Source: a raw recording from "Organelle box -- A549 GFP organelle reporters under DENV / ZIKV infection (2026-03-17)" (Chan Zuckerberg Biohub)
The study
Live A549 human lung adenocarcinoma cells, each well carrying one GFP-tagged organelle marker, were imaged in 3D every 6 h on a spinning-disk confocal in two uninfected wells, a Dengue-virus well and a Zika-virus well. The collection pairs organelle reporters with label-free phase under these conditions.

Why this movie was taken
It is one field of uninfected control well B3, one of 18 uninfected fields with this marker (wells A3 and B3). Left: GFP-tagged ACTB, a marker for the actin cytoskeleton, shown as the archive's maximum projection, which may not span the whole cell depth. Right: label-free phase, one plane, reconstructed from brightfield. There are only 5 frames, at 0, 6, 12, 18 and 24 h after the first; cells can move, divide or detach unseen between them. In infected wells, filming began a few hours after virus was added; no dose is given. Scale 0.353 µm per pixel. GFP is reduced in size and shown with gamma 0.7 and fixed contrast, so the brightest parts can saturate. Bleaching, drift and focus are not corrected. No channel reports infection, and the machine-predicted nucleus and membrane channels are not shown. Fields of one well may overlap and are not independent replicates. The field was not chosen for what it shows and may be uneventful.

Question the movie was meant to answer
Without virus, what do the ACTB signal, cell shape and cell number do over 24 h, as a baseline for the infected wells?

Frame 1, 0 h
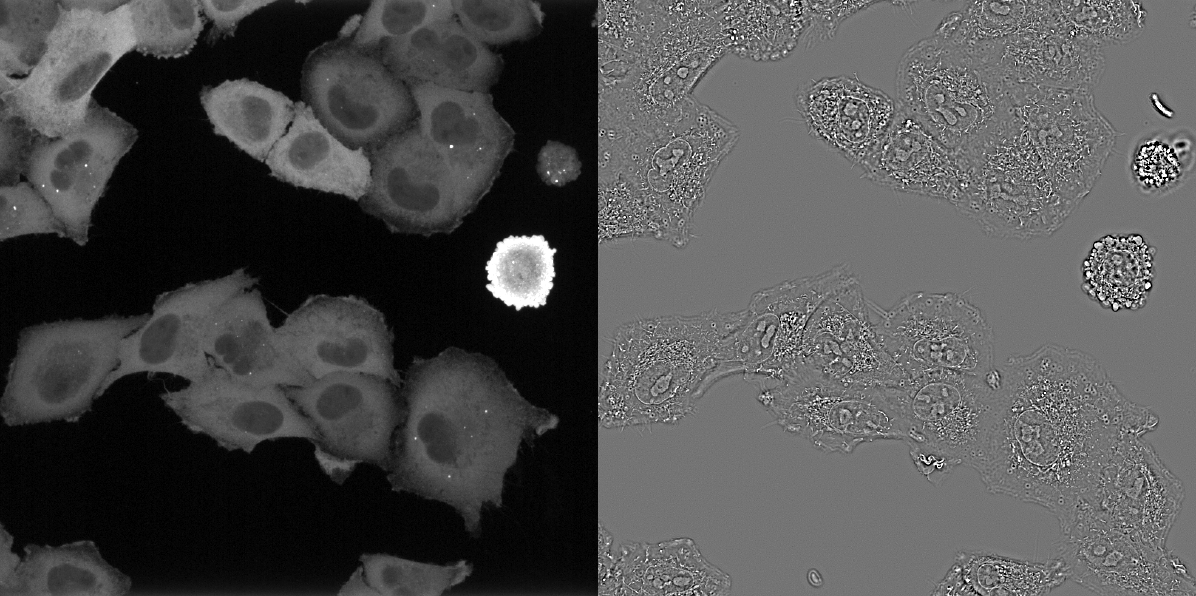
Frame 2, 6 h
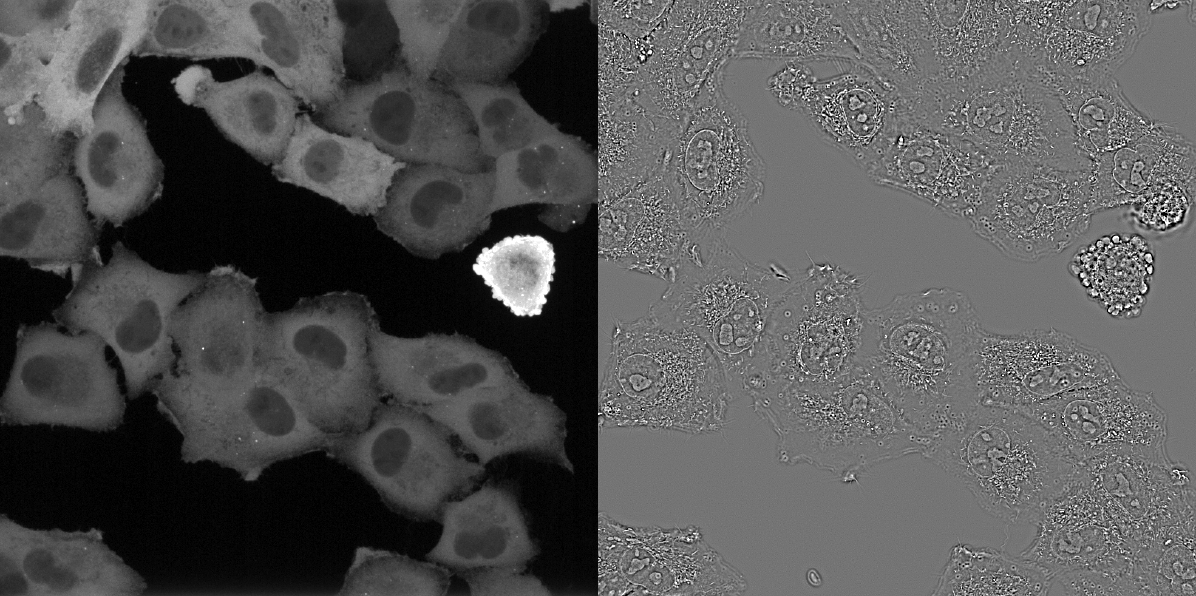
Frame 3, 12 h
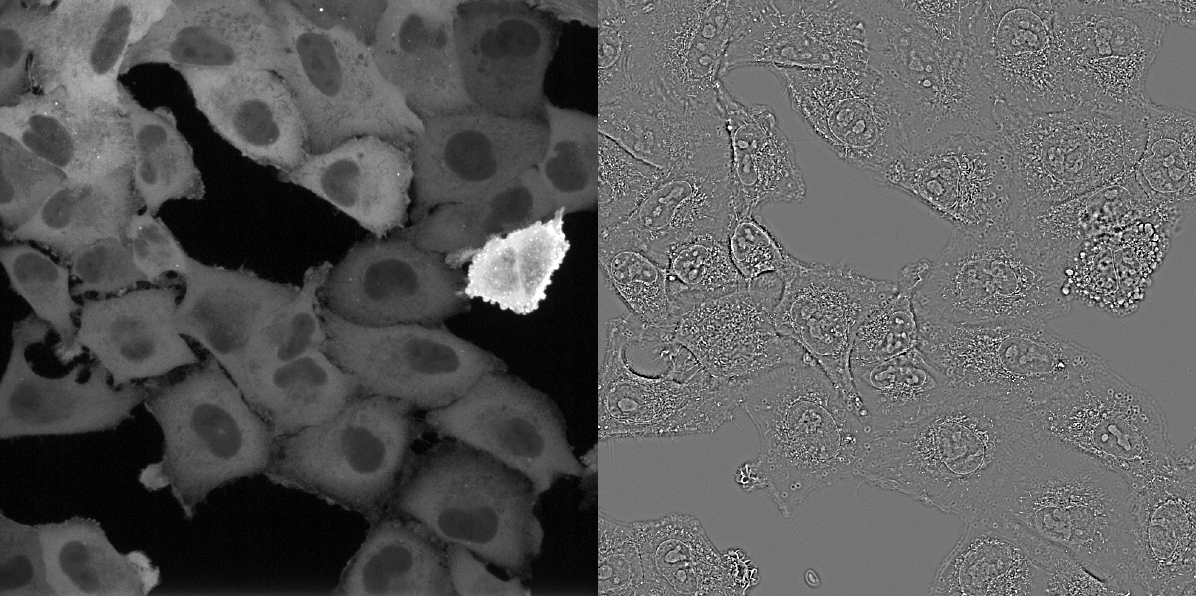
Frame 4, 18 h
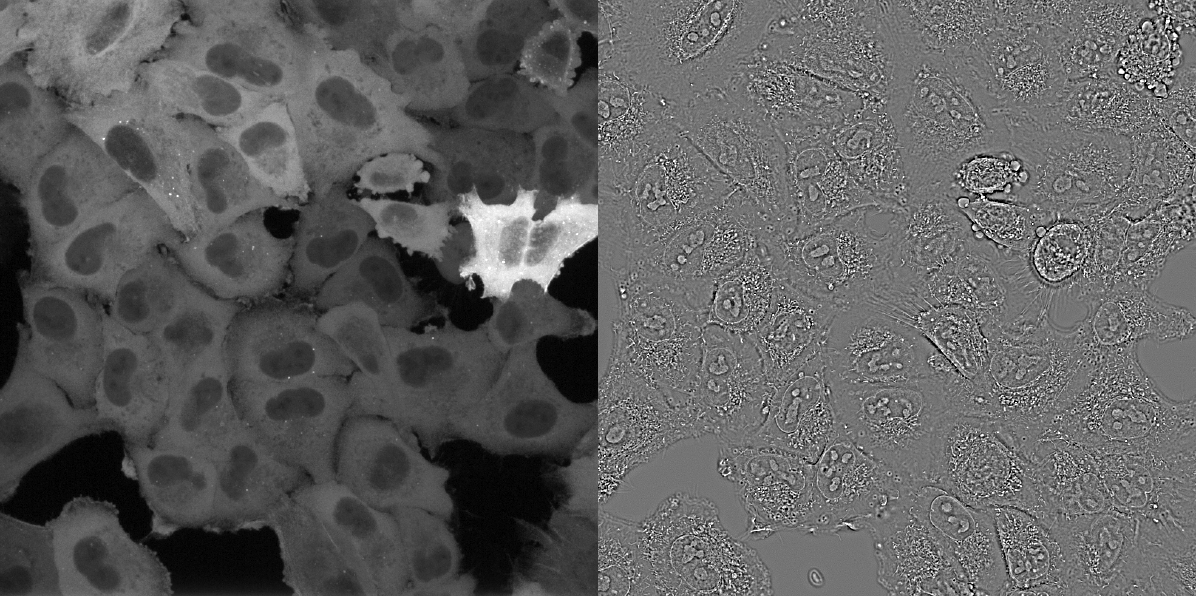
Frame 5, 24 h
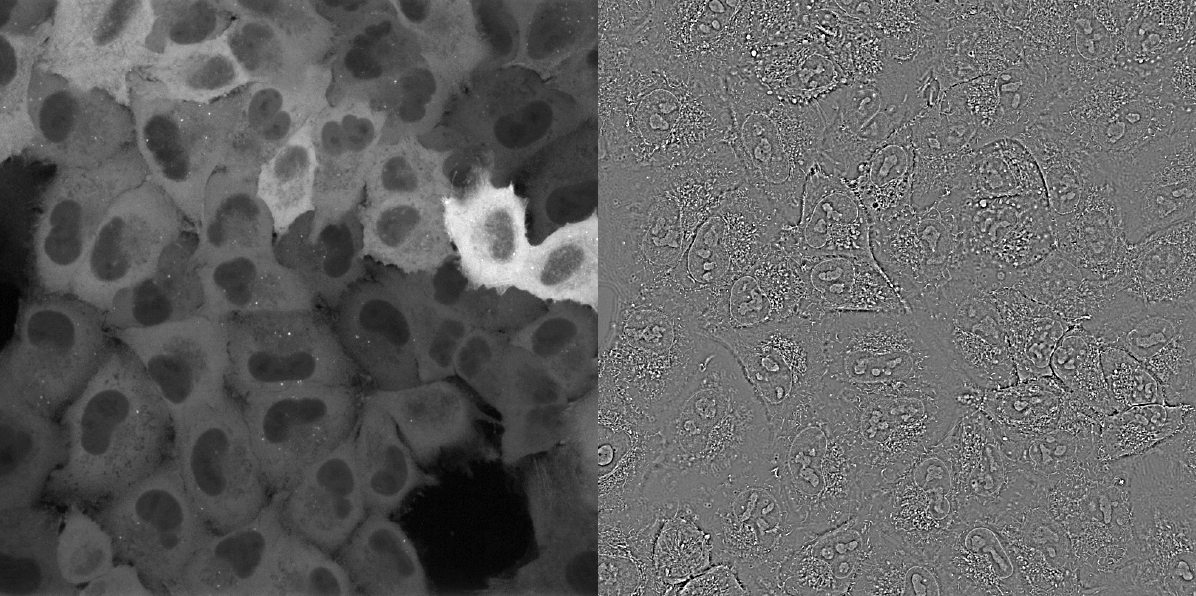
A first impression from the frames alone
A blebbing, apparently dying cell recovers, spreads and probably divides. Seen: the cell is round, covered in blebs and has one nucleus-like area at 0 and 6 h. At 12 h two nucleus-like areas lie across an ACTB-rich line while the rim still blebs. By 18 h it has concave, spiky edges, and by 24 h two flat bodies of similar brightness lie side by side. Established: ordinary mitotic rounding lasts about an hour, and persistent blebbing is often read as apoptosis. Inference: this was a long non-lethal blebbing state with poor adhesion or high cortical contractility, and the cell could still enter the cycle before spreading fully. The equal brightness of the two bodies favours daughters over fusion with a dimmer neighbour. In infected wells the same look could be miscounted as virus-induced death.

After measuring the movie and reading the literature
A blebbing round cell recovers and probably divides
In an uninfected well, one round, bubbling cell that could be mistaken for a dying one flattened over a day and probably divided into two, and the only other such cell that could be followed by its unusual brightness also flattened.

First the limits. Nobody saw this cell divide, there is no death or caspase reporter, and the z-stack that would count its nuclei at 0 h is not available. The claim concerns one cell.

The cell is real and does what the first reader described. At 0 and 6 h it is a compact body covered in blebs. By 24 h it has flattened into two bodies. Its place moves by about 12 µm at most, its projected area grows from 505 to at least 1494 µm², and its phase texture falls from twice the field's median to the median while other cells stay level. Its GFP stays well above any other cell's, a natural label that makes replacement unlikely.

The change to two comes between 6 and 12 h. One dark nuclear area of 132-151 µm² becomes two of 60 and 88. A line test that finds the visible boundary at 12 and 18 h (+0.40, +0.47) finds +0.04 at 6 h and a weak +0.15 at 0 h. Recent daughters are the best reading, at 0.8. Maximum projection and saturation could hide a second nucleus in a round cell; they could not create the flattening, which phase also shows. The bodies differ by 16 % in brightness, so the reader's equal brightness is only approximate.

How general is it? About 13 cells pass a texture threshold at 0 h in four uninfected fields. Only two can be followed by unique brightness, and both flattened. A compact pair in uninfected1_1 does not flatten in 24 h, though it gains cell bodies, and two beaded cells in uninfected2_6 stay beaded through 12 h or longer. The rest cannot be tracked securely; none was seen to die, and one in this field was lost. So recovery is not universal or counted as a rate.

Blebbing that is not death, and that ends in spreading, is known: freshly plated cells do it, usually within an hour (PMC6414319), and HT1080 cultures have spontaneous blebbers and blebbing daughters (PMC10778383). Recovery from apoptosis is known too but needs evidence absent here (PMC6170572). What is left is beaded frames over 12 h and a probable division without clear prior spreading. Ordinary post-mitotic blebbing could supply the 12 h frame, so the novel reading is 0.15.

The practical message is narrow: in uninfected wells a round, blebbing cell at one time point is not proof of death. It does not explain away late changes in infected wells, where texture peaks in one ZIKV field rose from 2 to 21. The cause of the state is untested. Imaging every 5-10 min with a DNA dye and caspase reporter, or the z-stacks at 0 and 6 h, would decide. The record has no paper and does not mention this.

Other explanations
1. Two nuclei, or two stacked or touching cells, already present at 0 h: about 0.12. For: round cell, projection, saturation, weak line of +0.15 at 0 h, lopsided dark area at 6 h. Against: +0.04 at 6 h against +0.40 at 12 h; one nuclear outline in phase at 0 h. The needed test, the z-stack, is not available here.
2. Replacement by another bright pair from beyond the right edge: about 0.03. Against: little displacement and a still-beaded rim at 12 h.
3. A second bright cell joined from the edge: about 0.04. For: one body is 16 % dimmer at 24 h. Against: both nuclei lie inside one beaded outline at 12 h.
4. True reversal of apoptosis, as cause of the bleb state: about 0.03. No death stimulus or nuclear fragmentation seen; not testable without a caspase reporter.
5. Prolonged mitotic arrest at 0-6 h: about 0.03. Against: nuclear outline with nucleoli at 0 h; mitotic cells seen here are smooth, with retraction fibres.
6. Focus, drift or display artefact: under 0.02.
Rivals 1-3 compete with the lineage; 4-5 concern only the state at 0-6 h.

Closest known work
Nearest: PMC6414319 (opened, passages): freshly plated stem cells bleb dynamically, then stop, attach and spread; 10-30% of the other cell types also bleb at first. Same: non-apoptotic blebbing ending in spreading. Differs: it typically subsides within an hour, against beaded frames at 0, 6 and 12 h here; no division while blebby in the passages read; not A549.
PMC10778383 (opened, passages): untreated HT1080 cultures contain spontaneously blebbing interphase cells; induced blebbing is reversible; daughters bleb while respreading. Differs: cell line, and no day-long fate of one spontaneous blebber in the passages read.
PMC6170572 (opened, passages): anastasis review; recovery after blebbing once a death inducer is washed out. Differs: lethal stimulus and caspase evidence, both absent here.
PMC10165398 (opened, passages): partial loss of adhesion rounds interphase cells, which stay viable and respread. Differs: detachment was chosen to avoid blebbing.
PMC7614879 and PMC10753850 (not opened, abstract or opening only): Ras and mitotic respreading; blebs as signalling hubs.
Left as new: only the long duration and a probable division without clear prior spreading, in one A549 cell.

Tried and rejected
Whole-image drift: phase correlation gave meaningless shifts (up to 250 px), GFP 0 to about 9 px. Region-based texture counts merged with crowded cells (first run failed). Peak-based texture counts find the known cell but also crowded flat cells, so they were not used as death or bleb counts. They do not show a general decline: at the 0.18 threshold peaks rise in the main movie (13, 12, 14, 19, 27) and uninfected2_6 (15, 15, 18, 23, 26) as cells crowd; at 0.28 they go 3, 1, 1, 4, 2 in uninfected1_1, 4, 2, 4, 4, 1 in uninfected1_8, 3, 5, 2, 2, 4 in DENV_3, and 2, 1, 4, 12, 21 in ZIKV_6. The late ZIKV rise is one field and was not classified by eye. Summed GFP as a conservation test: rejected for saturation, projection and edge clipping. The dim blebby cell (560,161 at 0 h) lies beside neighbours at 6 h and is then lost; death possible. A beaded cell at (560,60) at 18 h is not beaded there at 24 h; source and fate unknown. A large-bleb round cell in uninfected2_6 at 12 h is gone from that place at 18 h; fate unknown. My earlier statement that recovery repeats in 3 of 3 movies was too wide and is withdrawn.

